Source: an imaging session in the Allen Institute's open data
# In a sprinting mouse, the screen shapes which inhibitory cells stay active through a run

This mouse was supposed to lick for water when a picture changed. She was recorded doing so for 2 of 342 changes. What she did instead was run: about 1.9 km in 75 minutes, in 642 bouts with a median length of 3.3 s, separated by pauses of typically 1.6 s. One bout in ten reached 100 cm/s. Her visual cortex was therefore switched between rest and locomotion hundreds of times, almost without reward, in front of a blank screen, flashed photographs and a film.

The 530 inhibitory neurons recorded meanwhile show that running has no fixed effect on cortical inhibition. One camp of cells, commonest near the surface, is most active when there is nothing to see. Another, commoner at depth, is driven by images. The start of a run lifts both. As the run continues, the first camp keeps its rise on a blank screen and loses it during the film, whereas the second gains more during the film. A further set of large cells, concentrated at one depth, follows running whatever the screen shows.

## The circuit and the experiment

Inhibitory neurons in primary visual cortex come in several families. Parvalbumin (PV) cells inhibit the cell bodies of excitatory neurons, and somatostatin (Sst) cells inhibit their dendrites. Vip cells mainly inhibit Sst cells, which inhibit them in return. Neurogliaform cells, common in layer 1, spread inhibition diffusely. The classic account of locomotion is that it excites Vip cells, which silence Sst cells and so release the excitatory neurons.

In this five-month-old female, head-fixed on a running disc, inhibitory neurons of all families made the calcium indicator jGCaMP8s. Eight planes, each 400 µm across and nominally 28 to 294 µm deep, were imaged about 9.5 times a second. They span layer 1 and layer 2/3. The recording does not reveal any cell's family, so every family name attached to a result below is a guess. Activity is given as ΔF/F, the fractional rise in a cell's fluorescence above its baseline.

Five minutes of grey screen came first. Then, for an hour, one of eight photographs was flashed for a quarter of a second every three quarters of a second, repeating until it changed to another. On 208 occasions a flash was omitted. Five more minutes of grey followed, and finally ten showings of a 30-second film. The photographs were the protocol's second set, which by this stage a mouse has normally seen in at least one earlier session.

## Images drive one camp of interneurons and suppress another

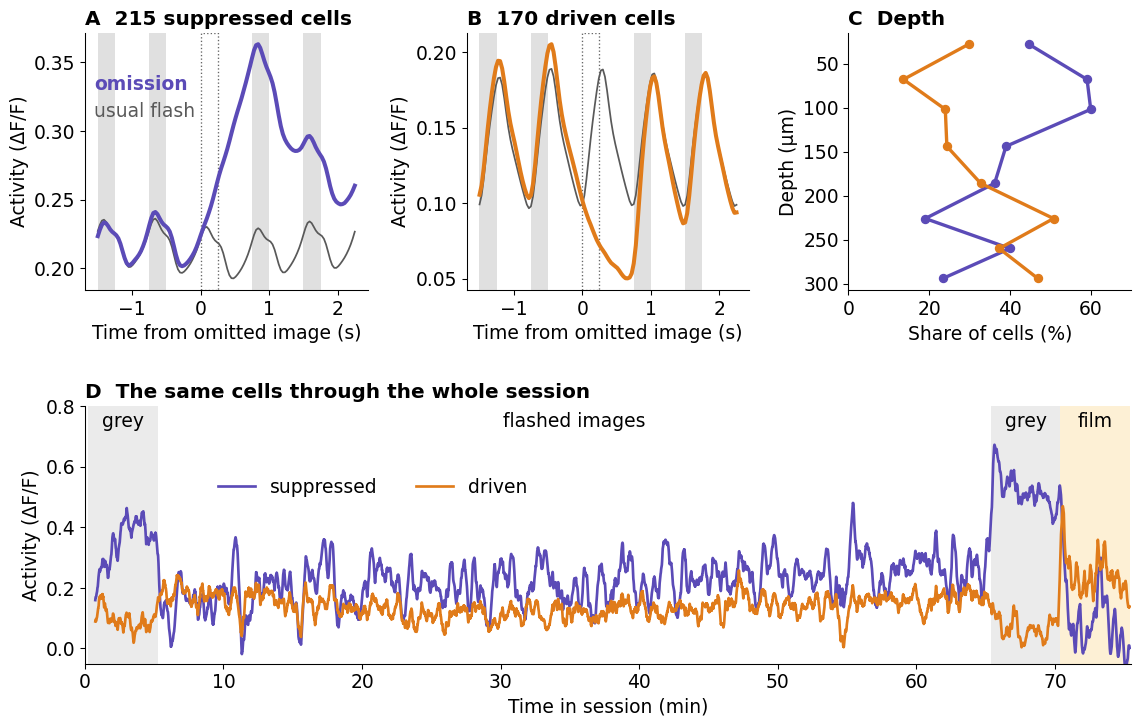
An omitted flash reveals what each cell would have done without the image (panels A and B, with flashes shaded). Over the whole flash cycle, 215 of the 530 cells (41%) were more active when the image was left out, and are called suppressed here. Another 170 (32%) were more active when it appeared, and are called driven. Excitation showed sooner: in the first 0.3 s, driven cells outnumbered suppressed ones two to one. Cells in neither camp were, on average, briefly excited and then suppressed. The camps are thus two sides of a continuum, but each cell's place on it was firm, agreeing between the two halves of the hour with a correlation of 0.94.

The balance tipped with depth (panel C). At 68 and 102 µm, 60% of cells were suppressed and 19% driven. From 226 µm down, 28% were suppressed and 45% driven. The camps were nevertheless intermingled in every plane, and among the brightest deep cells they were about equally common.

The suppression belongs to the cells themselves. The neuropil, the mesh of axons and dendrites around them, was mostly excited by images. Nearly all the suppressed cells, 211 of 215, remained so when its glow was discounted in full.

Other work suggests who these cells are. High-contrast gratings suppress many Vip cells and drive Sst cells (Millman et al., 2020, eLife), and familiar images in this task suppress most Vip cells (Garrett et al., 2020, eLife). The suppressed camp is probably rich in Vip cells, with some layer 1 types, and the driven camp in PV and Sst cells. Inhibition from the driven camp is the likeliest source of the suppression.

## The response to a missing image looks like the start of a lasting state

When a flash was omitted, the suppressed cells climbed almost linearly, gaining 0.12 ΔF/F before the next image turned them down. Such a ramp looks like a signal of surprise. Here it behaves more like recovery from inhibition.

The climb began about 0.2 s before the image was due, as it did in ordinary gaps, and an omission simply let it continue. When the flashes ended for good, the cells went on rising and stayed up (panel D). They averaged 0.27 ΔF/F in the last five minutes of flashes and 0.52 on the grey screen, and were still at 0.46 in its fifth minute. Of the suppressed cells, 93% rose at this transition. More tellingly, 89% had been more active on the opening grey screen, before any image that day, than during the first minutes of flashes. The film, which has no gaps, pushed them down to 0.07. The driven cells did the reverse, averaging 0.16 during flashes, 0.07 on grey and 0.23 in the film.

Across all cells, the average response to a missing flash predicted the change from flashes to grey (correlation 0.67) and, with opposite sign, from grey to film (−0.76). Movement does not explain the ramp. It measured 0.14 ΔF/F in 110 omissions during running and 0.13 in 24 at rest.

The simplest mechanism is a steady excitatory drive that each image interrupts. Expectation may still contribute. The ramp grew from about 0.08 in the first quarter of an hour to between 0.12 and 0.15 later, and a session with only one flash rhythm cannot separate a learned interval from a fixed recovery time.

## Running switches most cells on, and speed adds little

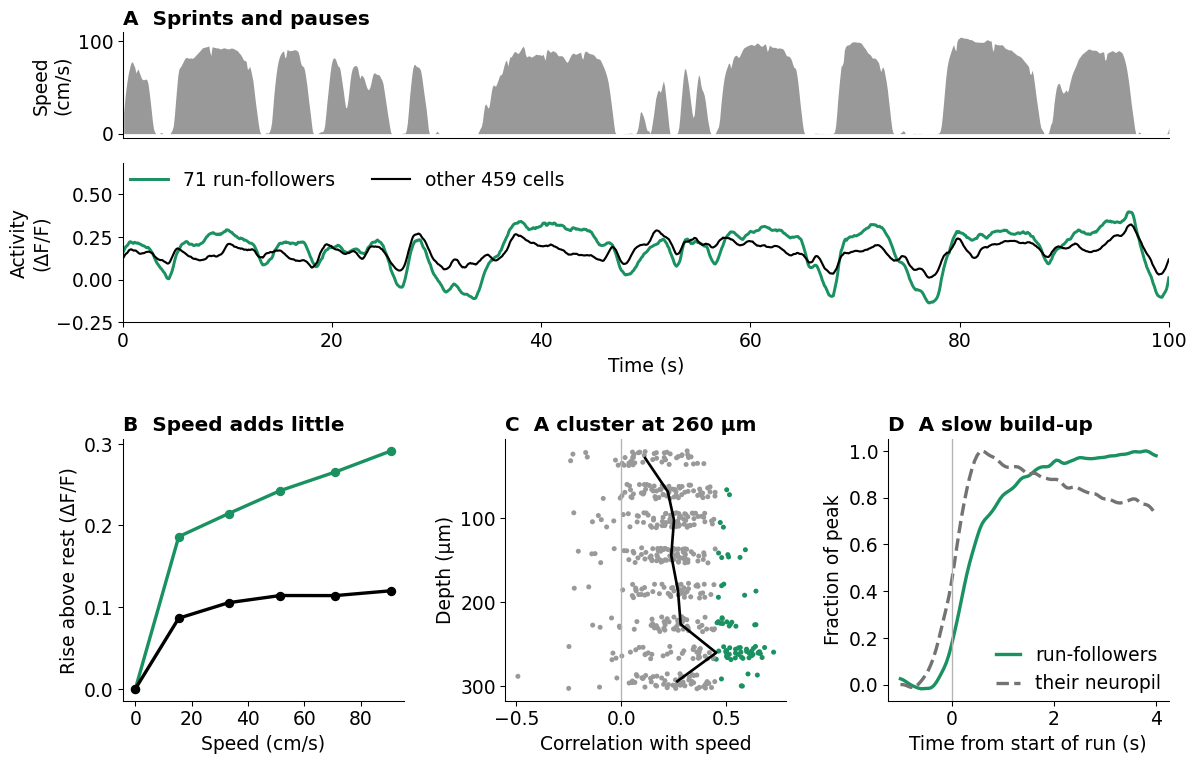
During the hour of flashes, 460 cells (87%) rose with running and only 22 (4%) fell, or 76% and 8% with the neuropil fully discounted. The median correlation with speed was 0.26, and it was weakest, 0.11, in the plane nearest the surface. Each cell kept its own degree of coupling, which agreed between the two half-hours with a correlation of 0.96.

This mouse covered an unusually wide range of speeds, and most cells made little of it (panels A and B). Apart from the strongest followers, described next, cells stood 0.105 ΔF/F above rest at 20 to 40 cm/s and 0.120 above rest beyond 80 cm/s. Nearly tripling the speed added about a seventh to the effect.

A response that depends on whether the animal runs, and hardly on how fast, suggests a change of brain state, such as the release of acetylcholine that accompanies locomotion. Saturation of the indicator could also flatten the curve, although the suppressed cells had room to become much brighter on the grey screen. The scarcity of cells that fall with running fits earlier evidence that Vip, Sst and PV cells all increase their activity during locomotion in front of a lit screen (Pakan et al., 2016, eLife).

## Large cells near 260 µm follow running most closely

Seventy-one cells tracked speed with a correlation above 0.45. These run-followers are the upper end of a continuum, and they include 29 suppressed and 18 driven cells. What sets them apart is where they lie (panel C). They made up 51% of the cells at 260 µm (38 of 75), against 21% in the plane above, 8% in the plane below and 5% in the five upper planes. Their cell bodies had a median cross-section of 178 µm² against 128 µm² for other cells, a gap that narrowed to 187 against 157 within the 260 µm plane. As expected of cells picked for tracking speed, they kept some sensitivity to it, rising from 0.22 ΔF/F above rest at moderate speeds to 0.29 at the fastest.

An effect concentrated in one plane could be an optical accident, and several observations argue that this one is not. The followers took about 1.5 s to reach 90% of their rise and then stayed up, whereas their neuropil peaked at 0.6 s and declined (panel D). After a stop they kept fading for nearly three seconds while the wheel stood still, which is hard to explain by a mechanical shift of the brain. With the neuropil fully discounted, 32 cells in this plane still qualified, against 18 in all other planes together. Bright cells here also followed speed more closely (0.51) than bright cells in the neighbouring planes (0.30 and 0.32).

One observation points the other way. Cells in this plane that brightened as the focus slowly drifted also tended to follow running more strongly (rank correlation 0.42), so small vertical movements may add to the signal.

PV cells have been found to shift from mostly negative to positive coupling with running at a depth of around 300 µm (Dipoppa et al., 2018, Neuron). Coupling to brain state also differs between fine molecular subtypes of interneuron (Bugeon et al., 2022, Nature). A reasonable guess is that the followers are a PV or Sst subtype settled near the base of layer 2/3. One column of cortex in one mouse cannot establish that they form a true sublayer.

## A run lifts both camps, but the screen shapes which stays up

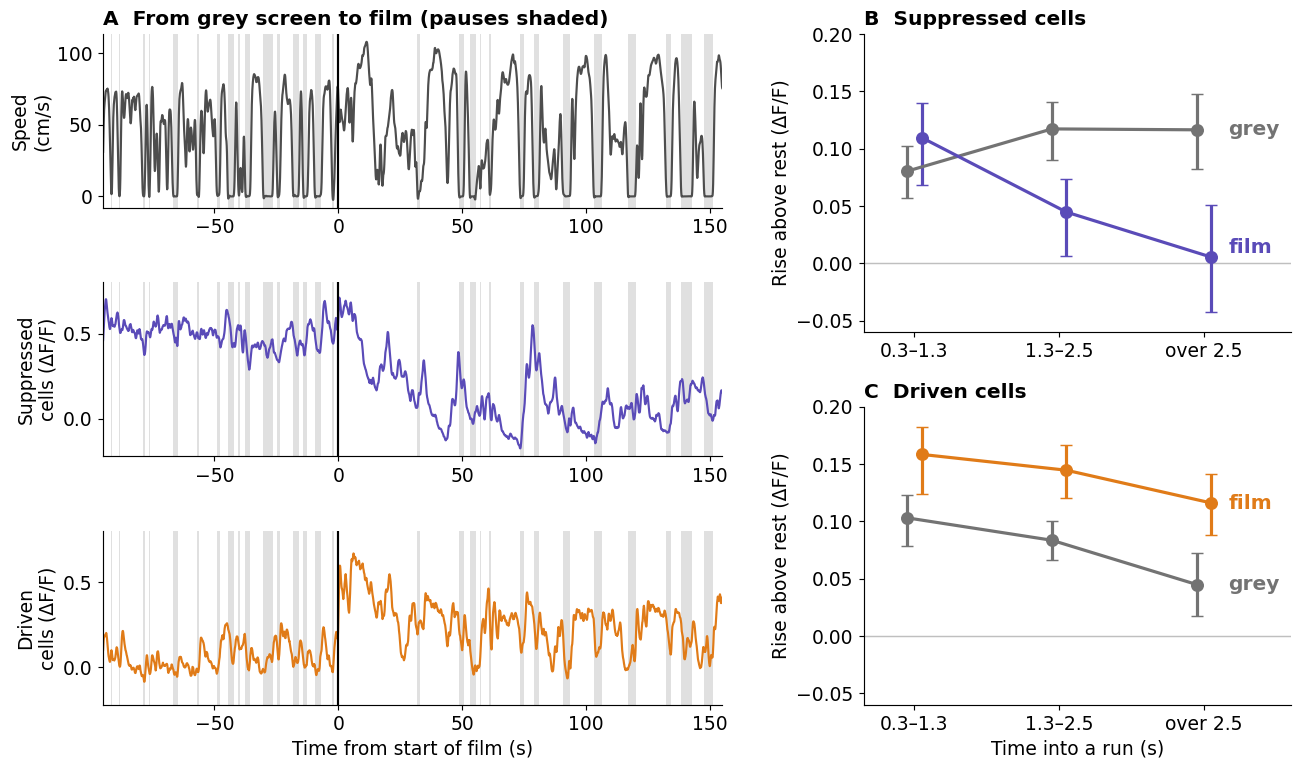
The closing grey screen and the film came back to back, and the mouse ran similarly in both, at median speeds of 66 and 70 cm/s. The figure shows the two camps without their run-followers. The film values compare running with pausing during the same scenes, and the bars give 95% intervals.

In about the first second of a run, both camps rose on both screens (panels B and C). The suppressed cells gained 0.08 ΔF/F on grey and 0.11 in the film, and the driven cells 0.10 and 0.16. The camps parted as the run went on. Beyond 2.5 s on grey, running added 0.12 to the suppressed cells and only 0.04 to the driven cells. During the film it added 0.01 to the suppressed cells, indistinguishable from nothing, and 0.12 to the driven cells. From grey to film, this lasting effect shrank in 85% of suppressed cells and grew in 72% of driven cells. The last minutes of flashes, which alternate picture and blank, let running hold up both camps, by 0.16 and 0.12. The run-followers responded in all three settings: 0.22 on grey, 0.31 during flashes and 0.18 in the film.

The exchange also occurred among cells above 150 µm alone, and with the run-followers counted in their camps. Fading of the preparation cannot easily explain it, because the opening grey screen, an hour earlier, gave nearly the same lasting effects as the closing one: 0.13 in suppressed cells and 0.03 in driven cells.

In separately labelled families, locomotion most boosts the responses of Sst cells to large stimuli and of Vip cells to small ones (Dipoppa et al., 2018), which fits the film favouring the driven camp. Pakan et al. (2016), however, found that running affected each family similarly on grey and during gratings, so the exchange may depend on the stimulus or on how cells are grouped.

One possible mechanism is competition. A run may begin by exciting both camps. On grey, the driven cells have little visual input to amplify. During the film, running strengthens their response, and the inhibition they send may then cancel the extra excitation reaching the suppressed cells. Alternatively, the film may simply hold the suppressed cells so low that only the jolt of starting gets through. Any competition is far from absolute. With scene and running accounted for, the camps still rose and fell together during the film (correlation 0.45). When it first came on, both were highly active for several seconds (panel A), perhaps because its sudden appearance aroused the animal.

## Running improves the image signal, and preferences hold

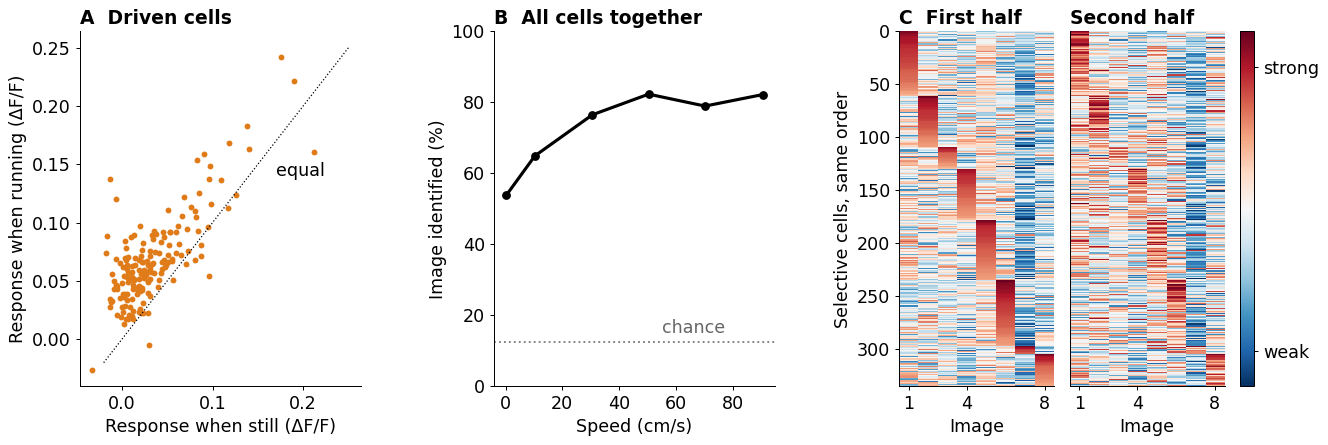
The driven cells answered a flash with an average of 0.034 ΔF/F at rest and 0.067 during running. The response was larger during running in 93% of them (panel A). It was reliably larger in 120 cells and reliably smaller in one. Like the sustained effect of running, it had reached its full size by 20 to 40 cm/s.

These cells were broadly tuned: 89% gave a positive mean response to all eight photographs, or about 70% with the neuropil fully discounted. Even so, a driven cell's best image evoked about three times the response of its worst, measured on independent flashes. Altogether 335 cells (63%) distinguished among the images, including 54% of the suppressed camp. The population's response to one repeated flash identified the photograph 80% of the time during running and 53% at rest, where chance is 12.5% (panel B). The advantage persisted when the two states were given equal numbers of examples.

Preferences changed little over the hour (panel C). The selective cells' profiles across the eight images had a median correlation of 0.81 between the first and second halves, against 0.82 between randomly interleaved halves. Only half of them kept the same best image, but random halves did no better (52%), so the swaps mostly reflect near ties and noise. There was a hint of slow change: the first and last quarters agreed at 0.63, and adjacent quarters at about 0.70. The population's mean response to a repeated flash also fell by about a third, mostly after the first quarter.

Interneurons are thought to pool the output of many nearby excitatory cells. A fixed, slightly biased pool would give broad but stable preferences like these, and stronger excitatory responses during running would make the biases easier to see.

## The circuit registers changes that the mouse does not report

A new photograph evoked a mean response of 0.056 ΔF/F, against 0.031 for the same photographs when repeated. The response was reliably larger in 225 cells (42%, or 31% with the neuropil fully discounted) and smaller in one, and in the population the boost was gone by the next flash. It appeared both at rest and during running, and it included 37% of the otherwise suppressed cells. It was common in the top three planes (55 to 62% of cells) and in the deepest (59%), but scarce at 226 and 260 µm (22 and 21%), where the run-followers lie.

Licking and drinking are unlikely causes. The sensor may have missed some licks, but only seven rewards came, all in the first eleven minutes, and the mouse did not slow after changes. The signal probably reflects inputs that have adapted to the old image being replaced by fresh ones.

The mouse was evidently seeing the screen. She slowed by about 7 cm/s after an omission. Her running also locked to the film, with speed profiles that correlated at 0.36 between showings, against about zero by chance. In all ten showings she averaged over 60 cm/s between the eighth and eleventh seconds, and in eight she then stopped within four seconds. Some of what looks like a response to a scene in such an animal will be a response to the running that the scene provokes.

## What this session leaves open

The session shows that, in one mouse, an interneuron's response to images predicts the visual setting in which running will keep it excited. It does not show that either camp inhibits the other, because no cell was manipulated. The film result rests on one five-minute block containing only about a minute of pauses. Without pupil measurements, running cannot be separated from the arousal that comes with it. Pauses were also brief, so rest here means a break between sprints, and a drowsy cortex may behave differently.

The competition idea makes two testable predictions. Molecular identification should find Vip cells concentrated in the suppressed camp. And silencing Sst cells during the film should let those cells stay active through a run.

